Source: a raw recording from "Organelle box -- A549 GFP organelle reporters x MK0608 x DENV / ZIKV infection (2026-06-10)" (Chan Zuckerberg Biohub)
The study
Live human lung adenocarcinoma cells (A549), each well carrying one GFP organelle marker and one mCherry virus reporter, are filmed in 3D on a spinning-disk confocal, with or without dengue or Zika virus, and with MK-0608 (an inhibitor of viral genome replication) or its solvent DMSO.

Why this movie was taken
It is one field of well 01, uninfected with 30 uM MK-0608, a drug-only control for the Zika wells. Top left: GFP-tagged G3BP1, a stress granule marker. Top right: label-free phase reconstructed from brightfield, one plane. Bottom left: mCherry reporter pAL17, a Zika translocation sensor; from general knowledge, such sensors are anchored in the endoplasmic reticulum and move to the nucleus when cut by viral protease. Bottom right: merge, GFP green, mCherry magenta. Four frames, at 0, 6, 12 and 18 h after the first; time since drug addition is not stated. 0.352 µm per pixel. GFP is a maximum projection that may miss part of the cell depth; gamma is 0.7, and bright parts can saturate. Bleaching, drift and focus are uncorrected. Cells can move, divide or detach between frames; fields may overlap.

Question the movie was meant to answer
Without virus but with the drug, how do the G3BP1 and sensor signals and the cells look over 18 h, and does anything change?

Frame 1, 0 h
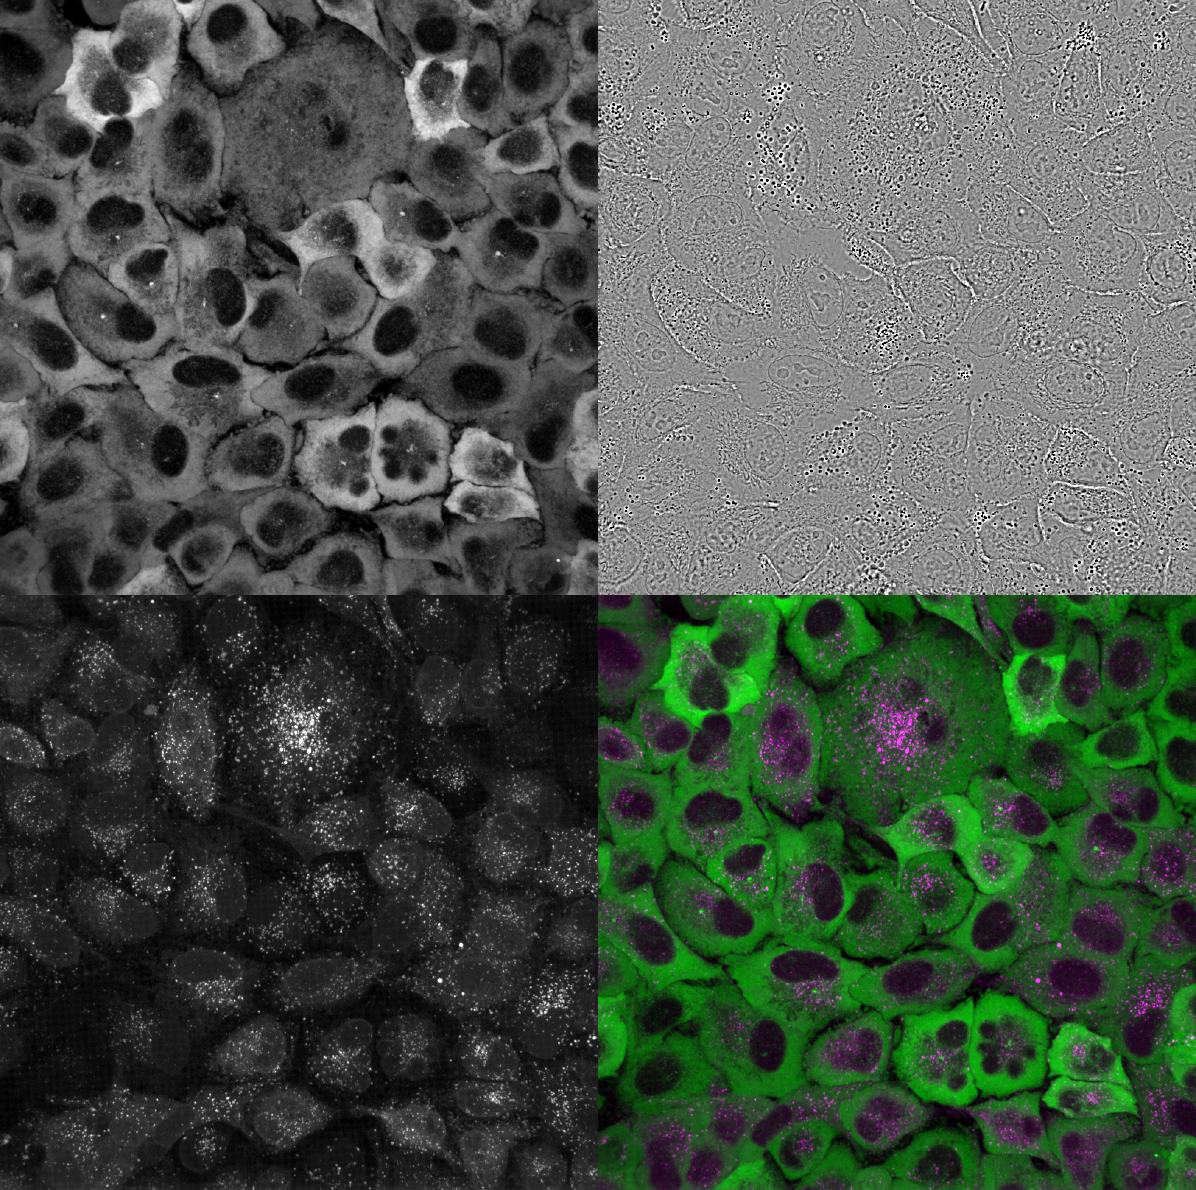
These A549 lung carcinoma cells carry two reporters that could register different consequences of Zika infection, but here there is no virus. G3BP1 is an RNA-binding protein that normally stays dispersed in the cytoplasm. When stress stalls translation, it condenses with untranslated mRNA into stress granules. The sensor is probably tethered to the ER until viral protease frees its mCherry to enter the nucleus, as in a related flavivirus reporter [PMC9640912]. MK-0608, a nucleoside analogue aimed at the viral polymerase, has no viral target here, so any change would reflect the drug, imaging or culture itself.

At this first time point the cells look unstressed by the G3BP1 criterion: it fills the cytoplasm smoothly and is largely excluded from nuclei, at levels that differ between cells. Several cells hold one or two bright juxtanuclear dots, too few for a typical stress granule response; they may be centrosome-associated or small aggregates. Most sensor signal is in perinuclear puncta, perhaps mCherry accumulating in lysosomes, but some cells also show a faint rim around the nucleus, as expected if part of it remains in the ER and nuclear envelope. A faint nuclear signal sets the baseline against which any translocation must be judged.

The cells form a nearly confluent sheet. One giant cell, about 65–70 µm across, and two neighbours with fragmented nuclei suggest earlier failed divisions, which aneuploid A549 cells can undergo without drug, so their cause is unknown.

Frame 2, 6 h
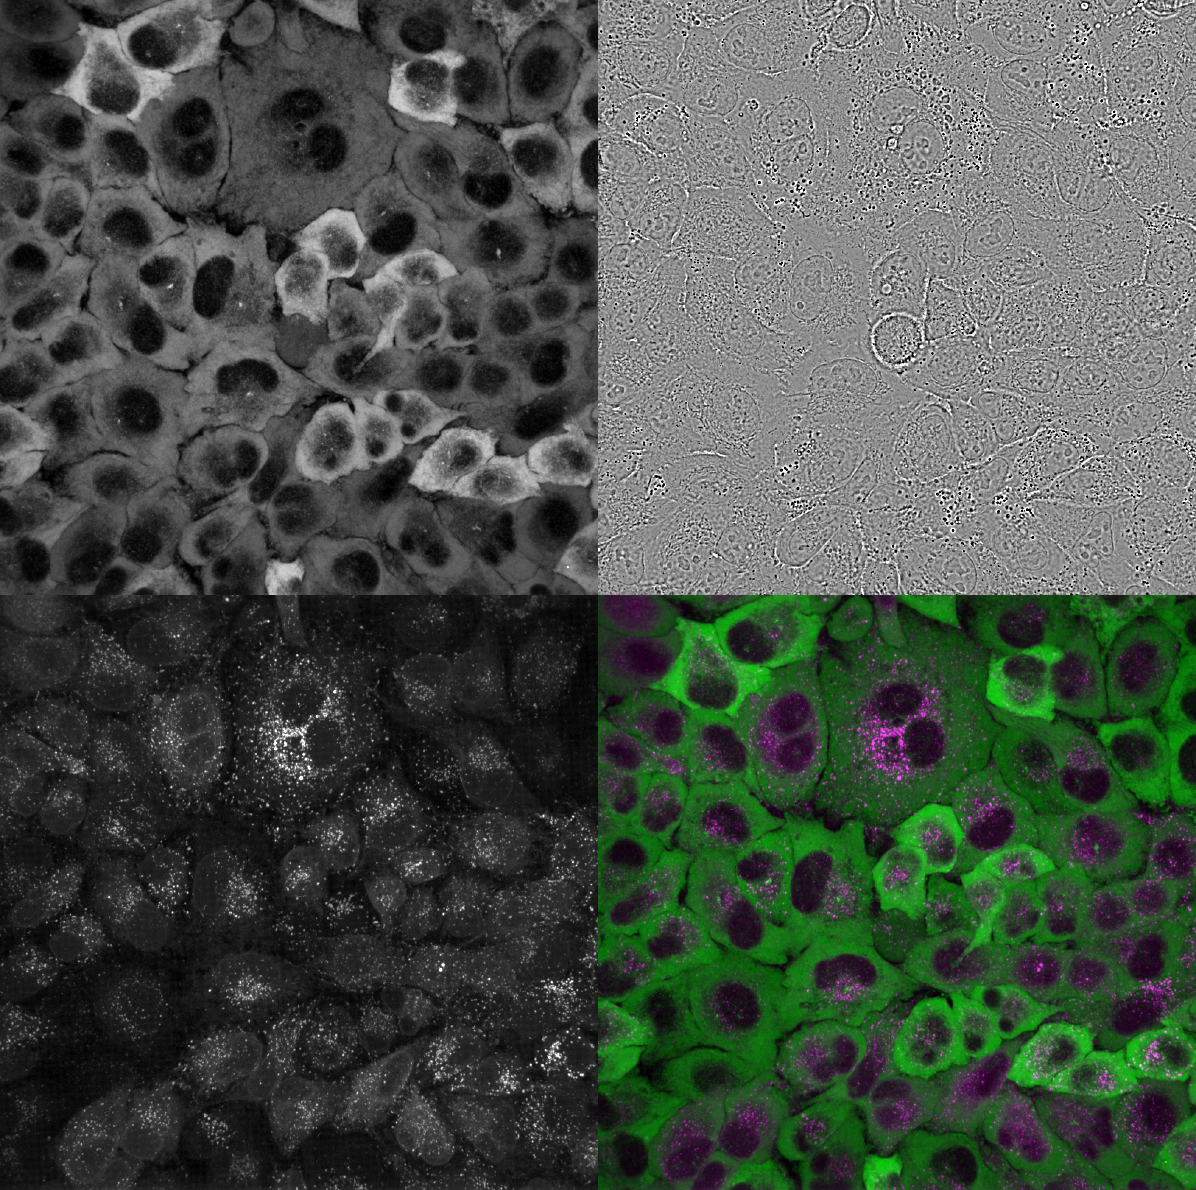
Over these 6 h the sheet apparently keeps proliferating. Where broad cells lay to one side of its centre there are now clusters of smaller ones, including side-by-side pairs that look like sisters, though no division was caught and migration could contribute. One cell near the middle has rounded up, with dim G3BP1 spread evenly and no nuclear void. This fits mitosis, in which the nuclear envelope opens, but no chromosome plate can be made out, so a detaching or dying cell is also possible. A second rounded cell at the giant cell's edge keeps a faint central dip in G3BP1, so its stage is less clear.

The giant cell now shows at least two nuclei with sensor puncta packed around and between them, supporting an earlier failed division; the second may have been hidden at 0 h. Near the former pair with fragmented nuclei sit three smaller G3BP1-rich cells, with micronucleus-like bodies among them, perhaps products of an abnormal division.

G3BP1 elsewhere stays diffuse, so the drug has provoked no visible stress granule response. Juxtanuclear dots persist, which either centrosome association or stable aggregates could explain. The sensor remains punctate, and its nuclear signal stays about level with that beside the nucleus, so there is no sign of cleavage.

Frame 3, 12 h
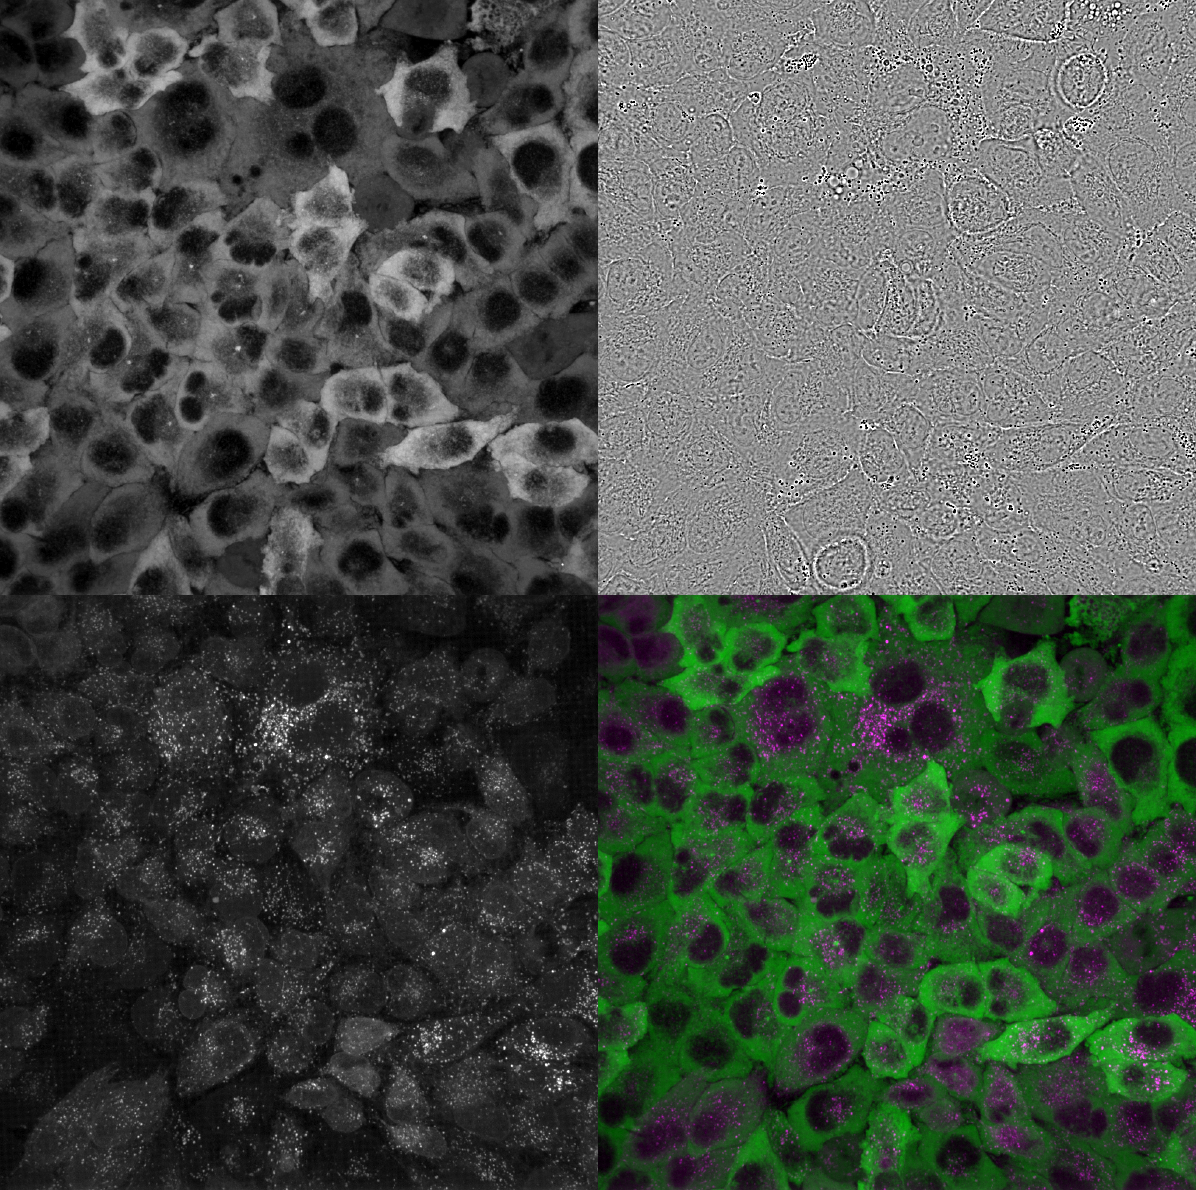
The sheet keeps entering mitosis under the drug, without virus. The earlier rounded cell is no longer seen, and three others have rounded up elsewhere, with dim, even G3BP1 and no interphase nuclear void. At least two contain a narrow central bar that excludes G3BP1, as chromosomes aligned on a metaphase plate would; the third has a smaller central gap in both reporters, probably condensed chromosomes too. That makes mitosis far more likely than death. A fourth, flatter dim cell holds two excluding bodies without a nuclear outline, possibly separating chromosomes, but completed division cannot be confirmed. Smaller, tightly packed cells now fill the area left of centre that broader cells held at 6 h.

Several of the small cells have lobed or fragmented nuclei, apparently more than before. Nuclei can re-form lobed after mitosis, but segregation errors, common in aneuploid lines, would also fit. Similar nuclei occur in the dataset's uninfected DMSO fields, so the drug is not needed to produce them. The giant cell keeps its two large nuclei plus a smaller body, neighbours cover some of its footprint, and round G3BP1-excluding inclusions, refractile like vacuoles, now lie near its edge.

G3BP1 remains diffuse with scattered juxtanuclear dots, so there is still no broad stress granule response. The sensor stays punctate. A few cells show a stronger diffuse signal across the whole cell, more like expression differences than protease-driven nuclear translocation.

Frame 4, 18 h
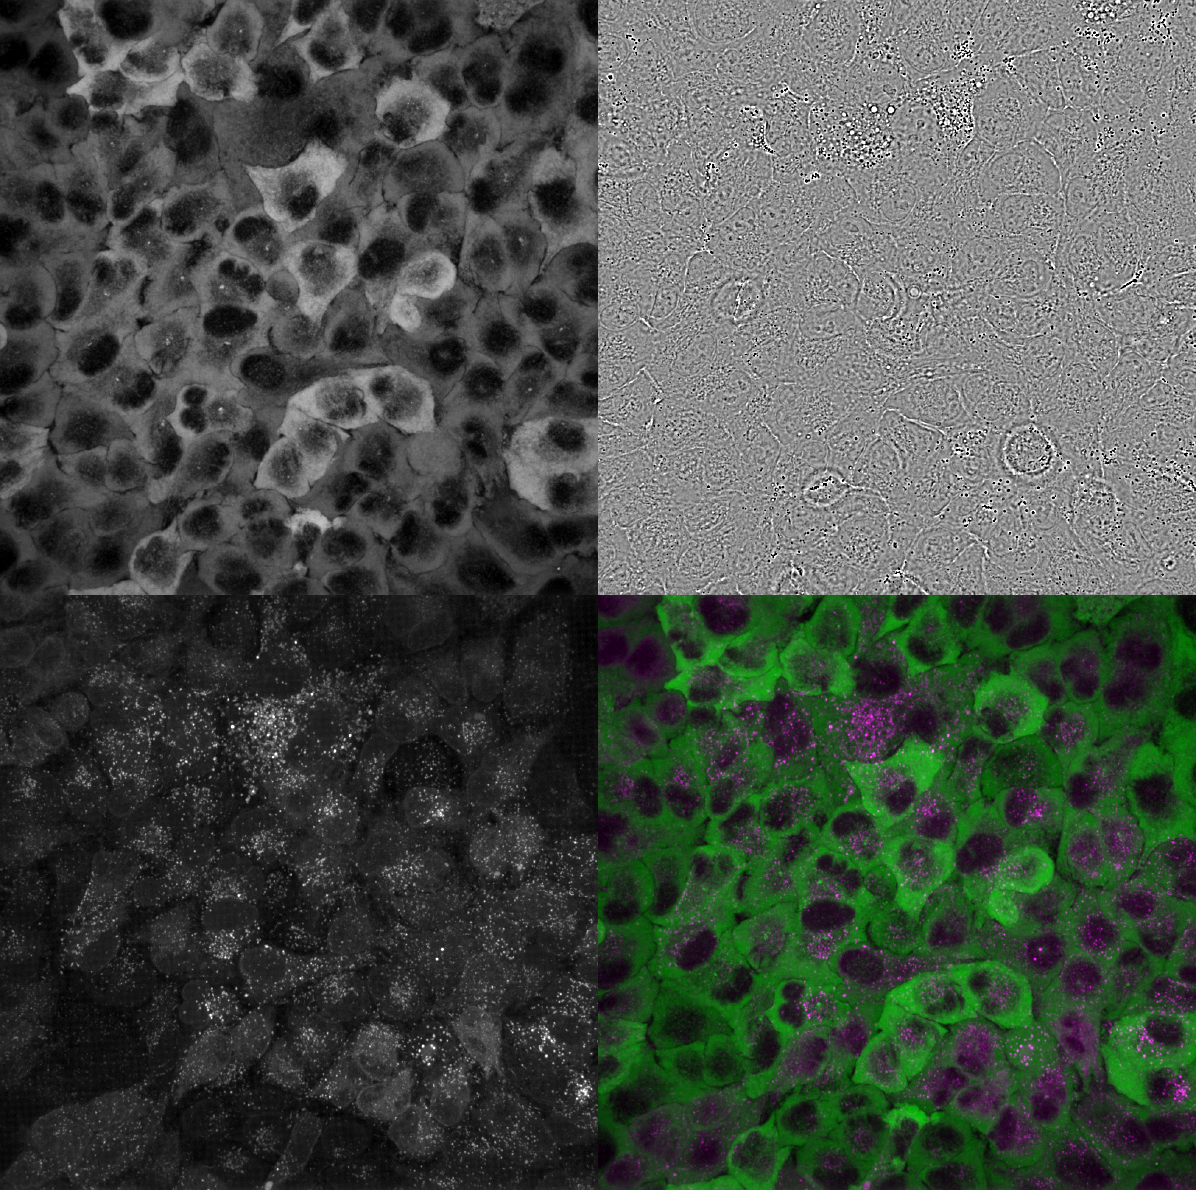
The sheet grows more crowded while both reporters stay at baseline. The three cells that were round at 12 h are no longer seen; flat cells with re-formed nuclei, some in close pairs, occupy or adjoin their places. That fits mitosis running to completion under the drug, although 6 h gaps prevent firm assignment of daughters. Another cell has rounded up, with even G3BP1 and no nuclear void. It shows no clear chromosome plate, so early mitosis is likely but not certain. A second rounded body, only about 11 µm across, lies among cells near the middle and could be a small or detaching cell.

Some lobed or multiple nuclei seen at 12 h apparently persist in the same cells, favouring lasting segregation errors over nuclei still re-forming after mitosis. Of two adjoining G3BP1-rich cells, one now looks small and round, perhaps shrinking or being squeezed out.

Neighbours crowd the giant cell, whose visible footprint has fallen from about 3,500 µm² at 0 h to about 1,500 µm². Its vesicles, plentiful from the start, are now packed together, with more large refractile ones, roughly overlapping its densest sensor puncta. That is compatible with endolysosomal accumulation, possibly with ageing or stress of this cell, but crowding and focus contribute.

Over 18 h, G3BP1 shows no broad granule response and the sensor no clear nuclear accumulation. A subtler drug effect would need a comparison across many fields.

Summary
G3BP1 binds RNA and condenses into stress granules when translation stalls. The sensor is probably anchored in the ER until viral protease frees its mCherry to enter nuclei. MK-0608 targets a viral polymerase that is absent here, so neither reporter has a viral trigger.

At 0 h, broad A549 cells form a nearly confluent sheet with diffuse cytoplasmic G3BP1 and mainly punctate sensor. By 6 h smaller cells, some in sister-like pairs, occupy part of the sheet, and crowding increases through 12 and 18 h; an approximate count of nuclear profiles rises from about 60 to about 100, though lobed nuclei may count more than once. Proliferation is the likely cause, although migration could contribute. Rounded cells recur at 6, 12 and 18 h. At 12 h at least two of three contain a plate-like bar excluding G3BP1, which identifies them as probably in metaphase, and by 18 h flat cells with nuclei have taken their places. Lobed or multiple nuclei are present from the start and seem commoner by 12 h. A giant multinucleate cell is crowded by neighbours, and its vesicles become densely packed by 18 h. Throughout, G3BP1 stays mostly diffuse and the sensor mostly punctate.

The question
Largely answered for this field. G3BP1 shows a few juxtanuclear dots but no widespread stress granules: small bright spots do not increase, whereas in a Zika-infected DMSO field of the same dataset they roughly double by 18 h. The sensor's nuclear signal stays about equal to that beside the nucleus; in the infected field that ratio rises from about 0.9 to 1.7. Mean G3BP1 signal falls by about 18%, against about 5% in two uninfected DMSO fields and 8% in another field of this well; bleaching, focus or a change in which cells are present could explain this. Granules that formed and dissolved within a 6 h gap would be missed, and projection could hide weak nuclear signal.

The cells do change: the sheet becomes denser with smaller cells (6–18 h) and lobed nuclei appear more frequent (12–18 h). The drug therefore causes no obvious widespread loss of cells and does not keep them out of mitosis. Two uninfected DMSO fields also grow denser and contain mitotic cells and lobed nuclei, so none of these features requires the drug. Whether it changes their rate cannot be judged from so few fields.

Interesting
1. The giant cell's vesicles, plentiful from 0 h, become packed near its densest sensor puncta by 18 h as its visible footprint falls from about 3,500 to 1,500 µm², and more of them look large and refractile. A cell at the field edge also looks foamy. This could be endolysosomal swelling in ageing or stressed cells, or the same vesicles crowded together. Confidence is moderate for the packing, low for their identity. LysoTracker or LAMP1 labelling, with DMSO controls, would test it.

2. Several cells have lobed or multiple nuclei, including a petal-like nucleus at 0 h. Failed cytokinesis or chromosome missegregation could produce them. Their presence is fairly certain and is shared with DMSO fields; the increase and any added drug effect are not certain. Imaging a histone marker every few minutes, with and without drug, would show their origin.

3. Many cells keep one or two juxtanuclear G3BP1 dots that do not become a broad granule response, and uninfected DMSO cells have them too. They could mark G3BP1 near centrosomes, or small aggregates of the tagged protein. Confidence in either is low. Pericentrin co-staining would test the first; cycloheximide, known as a stress granule inhibitor [PMC10824102], would help separate aggregates from true granules.

